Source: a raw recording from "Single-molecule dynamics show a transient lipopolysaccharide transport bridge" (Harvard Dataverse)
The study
The authors label one subunit of the machine (LptA, B, C, D or E) with a dye and record single molecules by TIRF microscopy, which lights only the side of each cell next to the coverslip. By general knowledge, these proteins carry LPS from the inner to the outer membrane. The cells are inferred to be live Escherichia coli.

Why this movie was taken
It is one of several recordings comparing cells with and without arabinose induction of an LptC-LptA fusion protein; this is an uninduced control. Grey is labelled LptB, the cytoplasmic ATPase of the inner-membrane complex (subunit inferred from strain number; tag and dye unknown). Cell outlines are not shown. No stimulus is recorded. There are 150 frames, 0.10 s apart (0 to 15.2 s), the start of a 41 s recording. The view is a spot-rich 30.7 µm square crop, 0.080 µm per pixel, lightly smoothed, with static background subtracted and fixed contrast; the brightest objects saturate. There is no bleach or drift correction. Spots can vanish by bleaching, blinking or leaving the lit zone; some may be dye on the glass. Brightness and spot counts cannot be compared between movies.

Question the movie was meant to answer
How do single LptB molecules behave over time without fusion induction, for comparison with induced cells?

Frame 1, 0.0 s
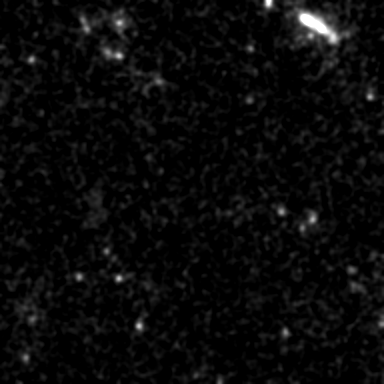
LptB is the ATPase that powers LPS export. In work on purified and cellular Lpt machines, two LptB subunits sit on the cytoplasmic face of LptF and LptG, and their ATP-driven closing and reopening pushes LPS from the inner membrane onto LptC. It then passes along a periplasmic bridge of LptA to LptD and LptE in the outer membrane. LptB does not span the membrane, so its motion reports what it is bound to. A complex bridged to the slow outer membrane should be nearly still, an unbridged inner-membrane complex should wander, and free cytoplasmic LptB should blur out within one 0.1 s exposure. The LptC-LptA fusion probably tests how that bridge affects mobility; here it is uninduced, giving the baseline.

At the start, labelled LptB is sparse: roughly twenty compact spots, alone or in small clusters that may share a cell, consistent with molecules slow enough to stay focused during the exposure. Faint, cell-sized haze could be faster LptB or cell autofluorescence. One saturated, rod-shaped body about 3 to 4 µm long is probably an unusually heavily stained cell, perhaps a damaged one, and cannot resolve single molecules. A single frame cannot yet separate bound LptB from dye on the glass.

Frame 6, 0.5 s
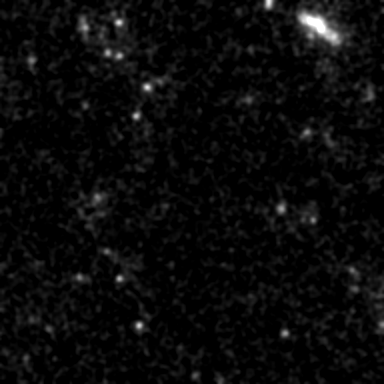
Many labelled LptB molecules stay put, which suits LptB anchored in a complex tethered to the outer membrane. Several isolated spots hold position within about 0.1 µm over 0.5 s, whereas an inner-membrane protein diffusing at a typical bacterial 0.1 µm²/s would spread roughly 0.4 µm. Dye stuck to the glass would be just as still.

Other LptB looks less settled. One molecule sharpens from about 0.3 s beside a patch that began as diffuse haze, then stays in place. It may have slowed on joining a complex, but recovery from a dark state or entry into the lit zone would look similar. A neighbour, faintly present from 0.1 s, flickers while staying within about 0.3 µm, suggesting confined rather than free motion. In a close pair elsewhere, one partner fades, with too little signal to tell bleaching from movement.

In the saturated cell, the bright label shifts along its length, hinting at some mobile LptB among many overlapping molecules.

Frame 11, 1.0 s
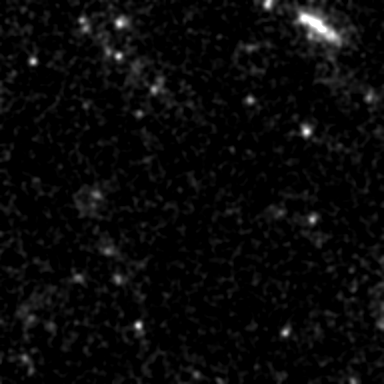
LptB now separates more clearly into a still majority and a few mobile molecules, as expected if only some inner-membrane complexes are held by a bridge at any moment. Several molecules remain within about 0.1-0.2 µm for another half second, probably through LptA-linked attachment to the outer membrane, though dye on the glass remains possible for any one spot.

One LptB stays put until about 0.8 s, then shifts roughly 0.5 µm by 1.0 s. Its immobile neighbours rule out stage drift. A bridge letting go could free it this way, but so could exchange of brightness with the dimmer molecule beside it. A second LptB nearby dims and wanders about 0.3 µm, less convincingly.

Elsewhere, a compact LptB fades from 0.6 s into weak haze, so it may have begun moving too fast to stay focused; bleaching over a hazy cell would look alike. Two other molecules brighten in place, more consistent with blinking or better illumination than with new assembly.

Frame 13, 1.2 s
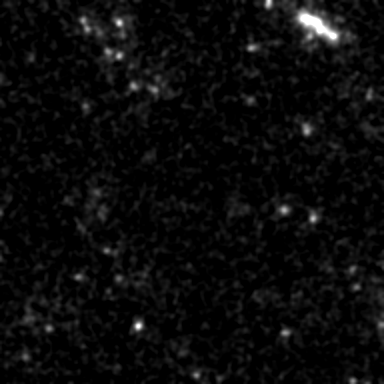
LptB probably keeps exchanging between slow and fast states, as expected if bridges form and break, but 0.2 s of data cannot prove it. One LptB that had faded toward haze after 0.7 s is compact again at 1.1 s, about 0.3 µm from the haze, and stays there at 1.2 s. It is back within about 0.1-0.2 µm of where it sat before fading, so a dye recovering on a complex still held there is simpler than a wandering complex docking. A second LptB, near the saturated cell, blurs at 1.1 s and sharpens at 1.2 s on the site it has held since the start, which again favours fluctuating signal.

Elsewhere, an isolated, steady LptB drops to a dim smear within one frame, and another vanishes just as abruptly. Such single steps favour bleaching or blinking over gradual escape. One close pair blurs at 1.1 s and returns at 1.2 s, so a single blurred frame is poor evidence of release.

Several bright LptB molecules remain within about 0.1 µm, extending the still fraction's hold.

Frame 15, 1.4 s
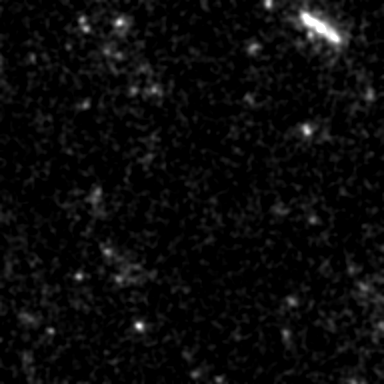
Most tracked LptB remains anchored, and this interval adds a caution about reading anchoring from single frames. One LptB broadens and dims at 1.3 s, then is compact again in the same place at 1.4 s. A tethered molecule with fluctuating signal explains this more simply than bridge release and recapture within 0.2 s. The brightest isolated LptB keeps its position throughout.

A stronger candidate for loss is an LptB that is bright at 1.2 and 1.3 s and leaves only weak haze at 1.4 s; its neighbour also dims, but stays in place. Bleaching or blinking fits the sharp drop, although release into fast diffusion could also leave haze. A compact LptB appears at 1.4 s several micrometres away, probably a different molecule.

Next to one steady LptB, diffuse signal persists at 1.3 and 1.4 s. It may be faster LptB in the same cell, which would place still and mobile pools side by side, but autofluorescence is not excluded.

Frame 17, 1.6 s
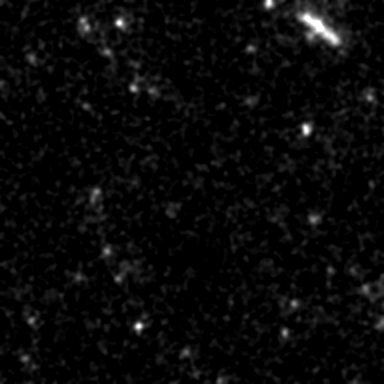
The still LptB molecules keep their anchorage, probably through complexes bridged to the outer membrane: the two brightest isolated molecules stay within about 0.1 µm through 1.6 s. A smeared molecule at 1.4 s sharpens in place at 1.5 s and brightens at 1.6 s. That suggests slowing or a tighter hold, but improved signal is equally possible. Nearby, another LptB is compact only at 1.5 s, with haze before and after, too brief to count as docking.

A close pair blurs at 1.5 s and returns almost in place, so a temporary signal drop is simpler than release and recapture of both molecules.

Losses are mixed. One LptB fades over two frames without moving, while another vanishes in one. Haze about 1.7 µm from the latter condenses by 1.6 s, but such a jump would need several µm²/s, far faster than typical inner-membrane complexes. These are probably different molecules, with bleaching or blinking explaining the loss.

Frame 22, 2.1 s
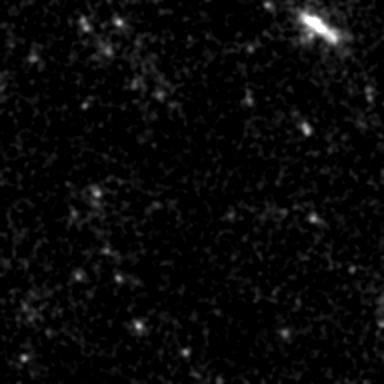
LptB mostly remains held, but one molecule gives better evidence that mobile and compact states alternate within a confined area. It stretches into a smear at 1.7 s, sharpens at 1.8 s, spreads to haze at 1.9 s, streaks over about 1 µm at 2.0 s, and is compact again near its starting point at 2.1 s. An unbridged or loosely held complex exploring a patch of membrane would do this; several dim LptB molecules in one cell could mimic it.

Two others may have come loose. One shifts about 0.4 µm while fading from 1.6 to 1.9 s, then leaves weak signal near its end point to 2.1 s, so a short move on a loose hold fits better than escape. Another stays within about 0.1-0.2 µm until 2.0 s, then appears dimmer and roughly 0.6 µm away, too fast a step to exclude a different molecule. Its neighbour disappears at 1.9 s and returns in place at 2.0 s, which favours blinking over unbinding.

The two brightest isolated LptB molecules remain anchored, although one dims sharply at 2.1 s.

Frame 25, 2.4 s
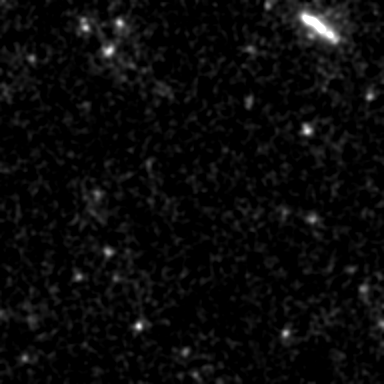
LptB mostly keeps its hold, and a molecule that seems to gather from haze is more simply a held one whose signal fluctuates. Beside the steady group near the close pair, LptB is dim at 2.1 s, brighter at 2.2 s, broader at 2.3 s and brightest at 2.4 s, but it stays within about 0.2 µm of a site it has occupied since the start. Capture by a bridge is therefore not needed; rising dye signal or a second molecule landing beside it would do. Another LptB, near the field's edge, sharpens from haze between 2.2 and 2.4 s within about 0.2 µm. It is a better candidate for slowing, though dye recovery fits too.

The reverse also appears: one LptB is sharp at 2.2 s, broadens at 2.3 s and leaves only haze at 2.4 s. This graded spreading suits loosening better than one-step bleaching, though fading over a hazy cell could look similar.

An LptB that disappears at 2.2 s returns in place at 2.3 s, and the close pair blurs and re-forms, favouring blinking over unbinding. The brightest isolated LptB stays anchored.

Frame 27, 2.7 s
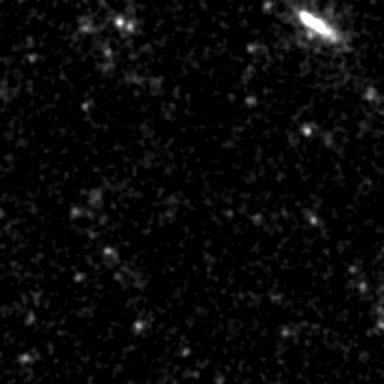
Most LptB keeps its hold, probably on bridged complexes: several isolated molecules, including the brightest two, stay within about 0.1 µm, although one dims in place. One LptB goes from a weak spot at 2.4 s to a smear over roughly 1-2 µm at 2.6 s, then is compact at 2.7 s. Compact signal has kept returning to this same site, within about 0.1 µm, since 0.1 s. A held molecule with a fluctuating dye is therefore simpler than a wandering complex being captured; faster LptB nearby or noise could supply the smear.

Near the close pair, the LptB that was brightest at 2.4 s dims over both steps but does not leave its site, again pointing to changing dye signal. One member of the close pair fades at 2.6 s and is lost at 2.7 s while its partner stays put, so bleaching or blinking of one dye is likelier than release of both. A compact LptB appears beside the steady neighbour at 2.7 s, too abruptly to say whether it docked or its dye recovered. Another molecule nearly disappears at 2.6 s and returns almost in place, favouring blinking over unbinding.

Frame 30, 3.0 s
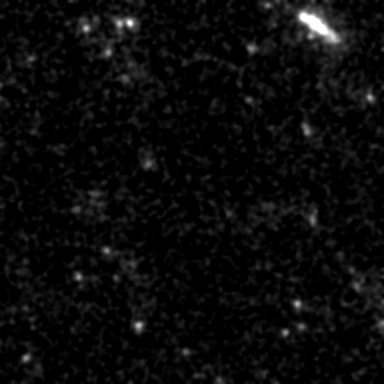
LptB continues to shift between firmly and loosely held behaviour, and one previously steady molecule now appears less tightly constrained. Among the brightest isolated LptB, this molecule is compact at 2.7 s, broadens at 2.8 s, then becomes elongated and dimmer by 3.0 s, while its centre stays within about 0.2 µm. Jiggling around an intact attachment would explain this better than release, although low signal or a second nearby molecule could also stretch the spot. Another bright isolated LptB remains compact and still throughout.

Two molecules emerge about 1.5 and 2.5 µm from a steady LptB. The farther one grows from weak haze at 2.8 s into a compact spot at 3.0 s, shifting roughly 0.3 µm; the nearer follows from 2.9 s. LptB was already compact at the farther place from 1.4 to about 1.9 s, so a dye recovering there, or a stable docking site being used again, is as likely as fresh capture.

Near the field's edge, an LptB sharp at 2.8 s slides about 0.5 µm by 3.0 s while dimming. That is better evidence of a loosely held or unbridged complex than of bleaching. An adjacent pair merely trades brightness, consistent with fluctuating dye signal.

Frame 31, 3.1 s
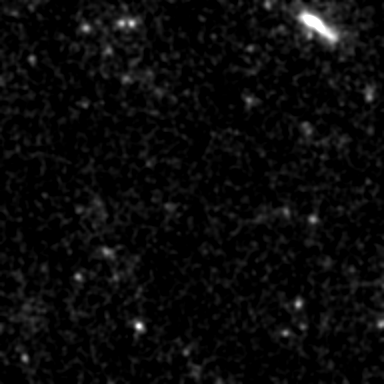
LptB shows no clear change of state in this 0.1 s step; its less settled molecules mostly fluctuate around fixed positions, as expected for complexes loosely held or seen with little signal. Of two LptB molecules that were elongated at 3.0 s, one becomes compact within about 0.1 µm of where it was. The other dims in place and takes on a faint two-lobed shape, with lobes roughly 0.5 µm apart. A complex moving over a small patch could do this, but two neighbouring molecules or noise would look similar. Farther toward the field's edge, a compact LptB seems to stretch along one direction. This is better read as two still molecules about 0.6 µm apart, since the same two positions have lit up separately from the first frames, and the dimmer one has just brightened.

One LptB near the saturated cell dims without moving, and another, over haze, nearly disappears, so bleaching or blinking is the simplest explanation. The brightest isolated LptB stays compact and still, and the close pair holds its position, continuing the anchored behaviour.

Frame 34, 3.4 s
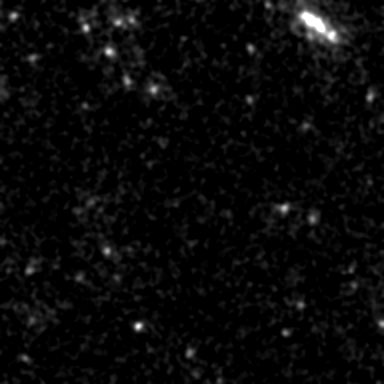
LptB gives a fairly good candidate for slowing, probably by capture of a wandering complex on an LptA bridge. Below the close pair, it goes from a faint spot at 3.1 s to a compact molecule at 3.2 s after shifting about 0.2 µm, then stays within roughly 0.2 µm through 3.4 s. Two nearby LptB molecules also brighten without moving appreciably, so changing dye signal or illumination may contribute.

The two-lobed LptB stretches into a streak over at least 1 µm at 3.2 s, weakens, and is a dim compact spot near its origin by 3.4 s. A loosely held complex exploring a small area could do this, as could two molecules. Another, beside a steady neighbour, disappears at 3.2 s and returns nearly in place, which favours blinking over release and recapture.

The two neighbouring LptB near the field's edge again look like one compact spot as the dimmer one weakens, with neither position moving, so both appear firmly held. The brightest isolated molecule remains anchored.

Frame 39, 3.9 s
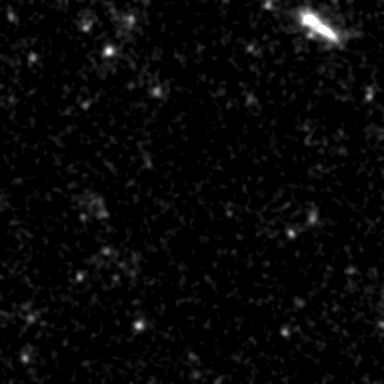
LptB again shows both held and loosely held behaviour, and the capture suggested at 3.4 s loses support: probably that same molecule, below the close pair, disappears in one frame at 3.5 s. With no visible wandering first, bleaching or blinking is simplest, so any docking was not shown to last.

Its neighbour gives better evidence of confined motion. It broadens, tightens by 3.6 s, dims, shifts about 0.4 µm as a smear at 3.8 s, and is compact again at 3.9 s, roughly 0.3 µm from its start. A complex moving on a loose tether would do this, as could two molecules. A brighter LptB nearby is briefly two-lobed at 3.5 s, then compact and brighter from 3.7 s, suggesting a firmer hold or stronger dye signal.

Elsewhere, one LptB fades in place and is lost at 3.8 s. The compact one appearing 2 µm away at 3.9 s is probably another molecule, since such a jump needs cytoplasm-like diffusion. The brightest isolated LptB stays anchored.

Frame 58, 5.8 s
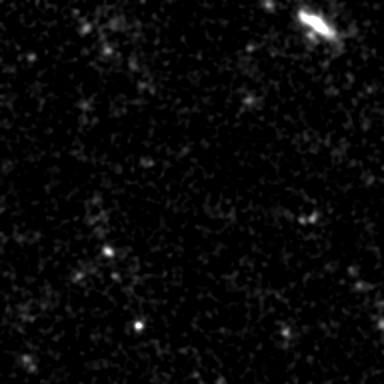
LptB gives its clearest sign so far of slow wandering, between firm anchorage and fast diffusion. One molecule, below and to the side of the second-brightest one, is nearly lost from view by 4.2 s, reappears by 4.9 s about 0.4-0.5 µm away, brightens, and shifts roughly another 0.7 µm by 5.4 s while staying compact. At 5.8 s only split haze remains. An unbridged or loosely held complex moving through the inner membrane fits; a replacement molecule could explain the first shift.

Several losses look like dye loss instead. At the field's edge, one of two still molecules 0.6 µm apart drops to background at 5.5 s while its neighbour is unchanged, as single-step bleaching would do. In the pair that traded brightness earlier, one member blinks before vanishing near 5.0 s; the other shifts by about half a micrometre before it is lost at 5.5 s.

In the hazy cell, a compact LptB at 4.8-5.0 s has dissolved into haze by 5.2 s and returns weakly at 5.5 s almost in place, so any hold was loose or its dye flickered. The brightest isolated LptB remains anchored, while a steady one near it brightens and broadens from 5.6 s, perhaps as a second molecule arrives beside it.

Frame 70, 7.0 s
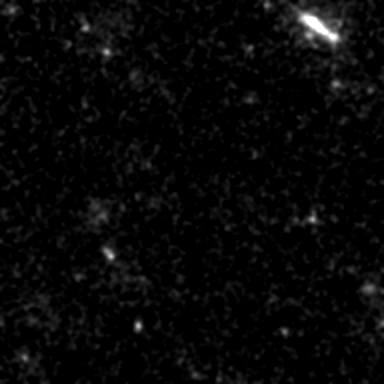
LptB gives its best capture candidate so far, and one steady molecule is joined by a second. Near the saturated cell, faint LptB appears at about 6.0 s, flickers while shifting about 0.6 µm, then brightens and holds within 0.1 µm from 6.6 to 7.0 s. Wandering followed by a firm hold suits a complex docking on an LptA bridge, although the faint early signal could belong to another molecule.

Near the brightest isolated LptB, new signal rises at about 5.9 s roughly 0.6 µm from a molecule whose own signal barely changes. The joint spot is lengthened and keeps the same axis through 7.0 s. Random jiggling on a tether should vary in direction, so two held complexes are likelier. Two LptB subunits in one complex would be too close to resolve.

The molecule that wandered in the previous seconds re-forms at 5.9 s, stays within about 0.3 µm and vanishes from full brightness in one frame at 6.6 s. Another, still since the start, is lost almost as abruptly at 5.9 s. Bleaching or blinking explains both better than a bridge letting go, since neither moves off first.

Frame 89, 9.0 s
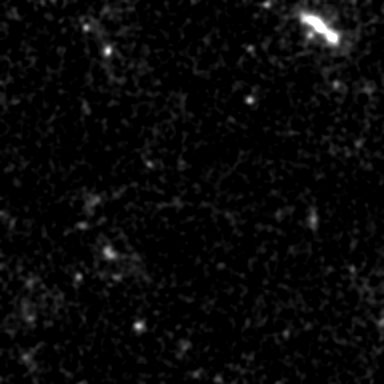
LptB already held mostly keeps its sites. The molecule that settled near the saturated cell stays within about 0.1 µm through 9.0 s, so it has now been held for over 2 s. In mid-field, two LptB between the saturated cell and the upper steady pair dim to about two-thirds from 7.1 to 7.7 s and recover by 8.4 s, on sites they have occupied since the start. Several other held molecules dip at the same time, so a slight change in focus or illumination explains this better than unbinding and docking.

One bright, steady LptB falls to about half its signal at 7.4 s and stays there without moving. One of two dyes may have gone dark, either on the paired LptB subunits of one complex or on two close molecules.

Other holds are shorter. Beyond the steady pair, LptB is compact from 7.6 s, stays within about 0.3 µm and is nearly gone by 8.4 s, suggesting brief binding or blinking. In the hazy cell, one compact LptB fades after 8.0 s while another, about 1.7 µm away, strengthens at 8.4 s; both are visible at 7.7 s, so these are probably two molecules.

The elongated spot resolves into two lobes about 0.6 µm apart by 8.2 s, supporting two held complexes.

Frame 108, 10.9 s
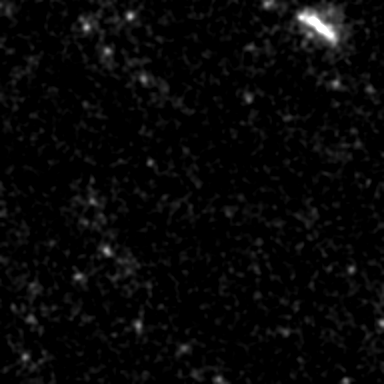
Some LptB holds for seconds while other LptB settles only briefly, as expected if bridges anchor only part of the inner-membrane pool. At the field corner beyond the upper steady pair, LptB gathers from haze at 9.1 s, shifts about 0.7 µm by 9.3 s, holds within about 0.1 µm until 10.7 s, then blurs by 10.9 s. A complex docking and coming loose would look like this, though dye fluctuation could end it too. The molecule near the saturated cell stays held throughout.

Beside the lower member of the upper steady pair, compact LptB appears at 9.6, 10.3 and 10.9 s at separate places, with haze between. Mobile LptB pausing briefly, or several molecules, would explain this. About 5 µm below the pair, a bright LptB is present only from 9.4 to 9.8 s, so brief binding or blinking is possible.

Dye loss accounts for other changes. One LptB still since the start drops to background at 9.6 s, and the elongated spot shortens by 9.2 s as its second member goes dark. The brightest isolated LptB falls to about half its signal at 10.2 s without moving, so it probably carries more than one dye; two LptB subunits in one complex or two close molecules would do.

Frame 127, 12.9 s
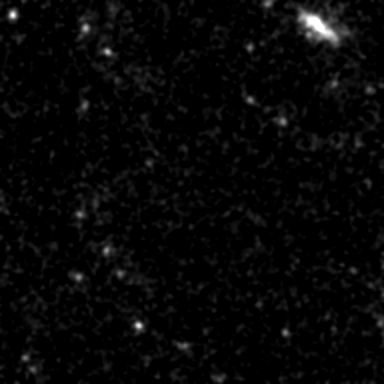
LptB at the field corner is probably caught again while much of the labelled pool stays held. After fading to haze at 10.9 s, it is compact by 11.4 s, shifts about 0.5 µm by 11.8 s, then holds within about 0.1-0.2 µm and brightens to 12.9 s. This site lies about 0.7 µm from the earlier hold. A complex that lets go of one bridge and docks on another nearby would do this, as would two molecules with recovering dyes.

Below the saturated cell, another LptB creeps about 0.5 µm from 11.2 to 12.9 s, flickering out at 11.8 s, so it is probably loosely held. A neighbour is compact within about 0.3-0.4 µm from 11.7 s, brightest at 12.5 s, and fades soon after, a brief or loose hold.

In the hazy cell, two compact LptB coexist 1.7 µm apart at 12.5 s, confirming at least two molecules; one holds from 12.2 to 12.9 s, the other is lost. The place about 5 µm below the pair stays empty, so that visit was brief. The brightest isolated LptB regains full signal at 11.0 s without moving, as a dye returning from a dark state would. The molecule near the saturated cell has now been held for about 6 s.

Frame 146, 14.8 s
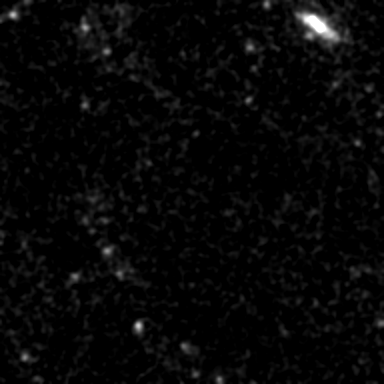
LptB keeps both behaviours: the corner molecule stays held while others remain loose. Beyond the upper steady pair, the corner LptB dims but stays within about 0.2 µm to 14.8 s, so the complex has now been held for roughly 3 s. This suits attachment to an LptA bridge, though docking and dye recovery remain indistinguishable. The molecule near the saturated cell has been held for about 8 s.

In the hazy cell, the LptB held until 12.9 s dims to weak signal by 13.2 s; from 13.8 s a compact one lies about 0.5 µm away and flickers within about 0.2 µm to 14.8 s. The complex may have shifted to a new hold, or a second molecule may be seen.

About 5 µm below the pair, LptB appears at 13.3 s where one paused briefly at 9.4 to 9.8 s, moves about 0.6 µm by 14.5 s and is lost in one frame. A loosely held complex exploring a patch of membrane fits, with bleaching, blinking or escape ending the view. A dimmer molecule below the pair fluctuates at a fixed site, as a held complex with an unsteady dye would. The pair's lower member brightens to 13.9 s, then dims in place. The brightest isolated LptB stays anchored, although it lengthens slightly at 14.8 s.

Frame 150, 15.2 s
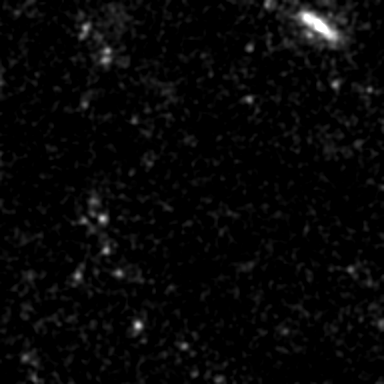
LptB ends this excerpt much as it began, with a mostly anchored pool and a few short-lived changes, but the corner molecule does not stay. It is still compact at 14.9 s, dimmer in place at 15.0 s, and only faint, spread signal remains at 15.1 s, ending a hold of about 3 s. Bleaching or blinking is at least as likely as a bridge letting go; the faint signal reaches about 0.4 µm from the site, so release into faster motion is not excluded. The molecule near the saturated cell stays held to the end, for more than 8 s.

In the hazy cell, LptB gathers from haze at 14.9 s into a compact molecule that stays within about 0.1 µm from 15.0 to 15.2 s, too short to call docking. Beside the upper pair's lower member, a second LptB appears at 14.9 s and remains about 0.6-0.9 µm away, probably another molecule slowing or regaining dye signal.

The brightest isolated LptB is compact again from 14.9 s, so its slight lengthening was transient. Without induction, LptB thus shows prolonged anchoring alongside brief, ambiguous exchanges.

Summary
LptB powers LPS export from the cytoplasmic face of the inner-membrane complex, and its motion reports what that complex is attached to. In other work, LptA connects this complex to LptD in the outer membrane [PMC8727689]. Much of the sparse labelled LptB here behaves as if held: the brightest isolated molecule stays within about 0.1 µm from 0.0 to 15.2 s, and seven other sites are occupied throughout with scatter near the localisation limit.

A smaller share is less settled, and briefly tracked molecules spread at roughly 0.02 µm²/s. One smears and re-forms between 1.7 and 2.1 s, and another wanders about 1 µm between 4.2 and 5.5 s. The best capture candidate wanders about 0.6 µm near the saturated cell from 6.0 s, then holds from 6.6 to 15.2 s. At a field corner, LptB holds from 9.3 to 10.7 s, fades, and holds again about 0.7 µm away from 11.8 to 14.9 s. Several held molecules vanish in one step without moving first (5.5, 5.9 and 9.6 s), as bleaching would do. The overall mix shows no clear trend, as expected for a steady, unstimulated system.

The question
Partly. Without induction, single LptB molecules are mostly still for seconds (0.0, 1.6, 3.1, 7.0 and 15.2 s), with a minority loosely held or mobile (1.7-2.1 s, 3.6-3.9 s, 4.2-5.8 s, 13.3-14.5 s). This fits an inner-membrane pool only partly anchored by bridges. The movie does not show that bridges cause the stillness. Dye on glass would also be still: in a companion uninduced recording with cell outlines, two of eight long-held spots and nearly half the brief ones lay off cells. Confinement without a bridge is also possible, since the inner-membrane protein TonB roams only about 0.27 µm in radius and the outer-membrane protein FepA about 0.18 µm [PMC5147803]. Binding lifetimes are confounded by bleaching and blinking, and fast molecules blur and are undercounted. The effect of induction cannot be judged: similar rough tracking gave about 0.01 µm²/s in one other uninduced and one induced recording, so the two uninduced recordings already differ as much as either differs from the induced one.

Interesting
1. LptB may be caught after visible wandering near the saturated cell at 6.0-6.6 s, then held for more than 8 s. At the corner, one complex may have let go and docked on a second site nearby. Confidence is low to moderate, because dye recovery or separate molecules could mimic both. Two-colour LptB-LptD imaging, fixed cells and unlabelled-strain controls would test it.

2. Some single LptB spots drop to about half their signal without moving: one from 7.4 s, and the brightest from 10.2 s until it recovers at 11.0 s. The two LptB subunits of one complex, both labelled, would do this; two close complexes or dye on glass would too. Confidence is low. Bleaching-step counts in a strain with sparse labelling would tell.

3. Two held LptB molecules sit about 0.6 µm apart: a second signal joins a steady one at 5.9 s, the two resolve at 8.2 s, and the second is gone by 9.2 s. A similar still pair lies near the field's edge. Export machines might cluster, or these may be neighbours by chance. Confidence is high for two emitters, low for clustering. Spatial statistics against random placement within outlined cells would test it.

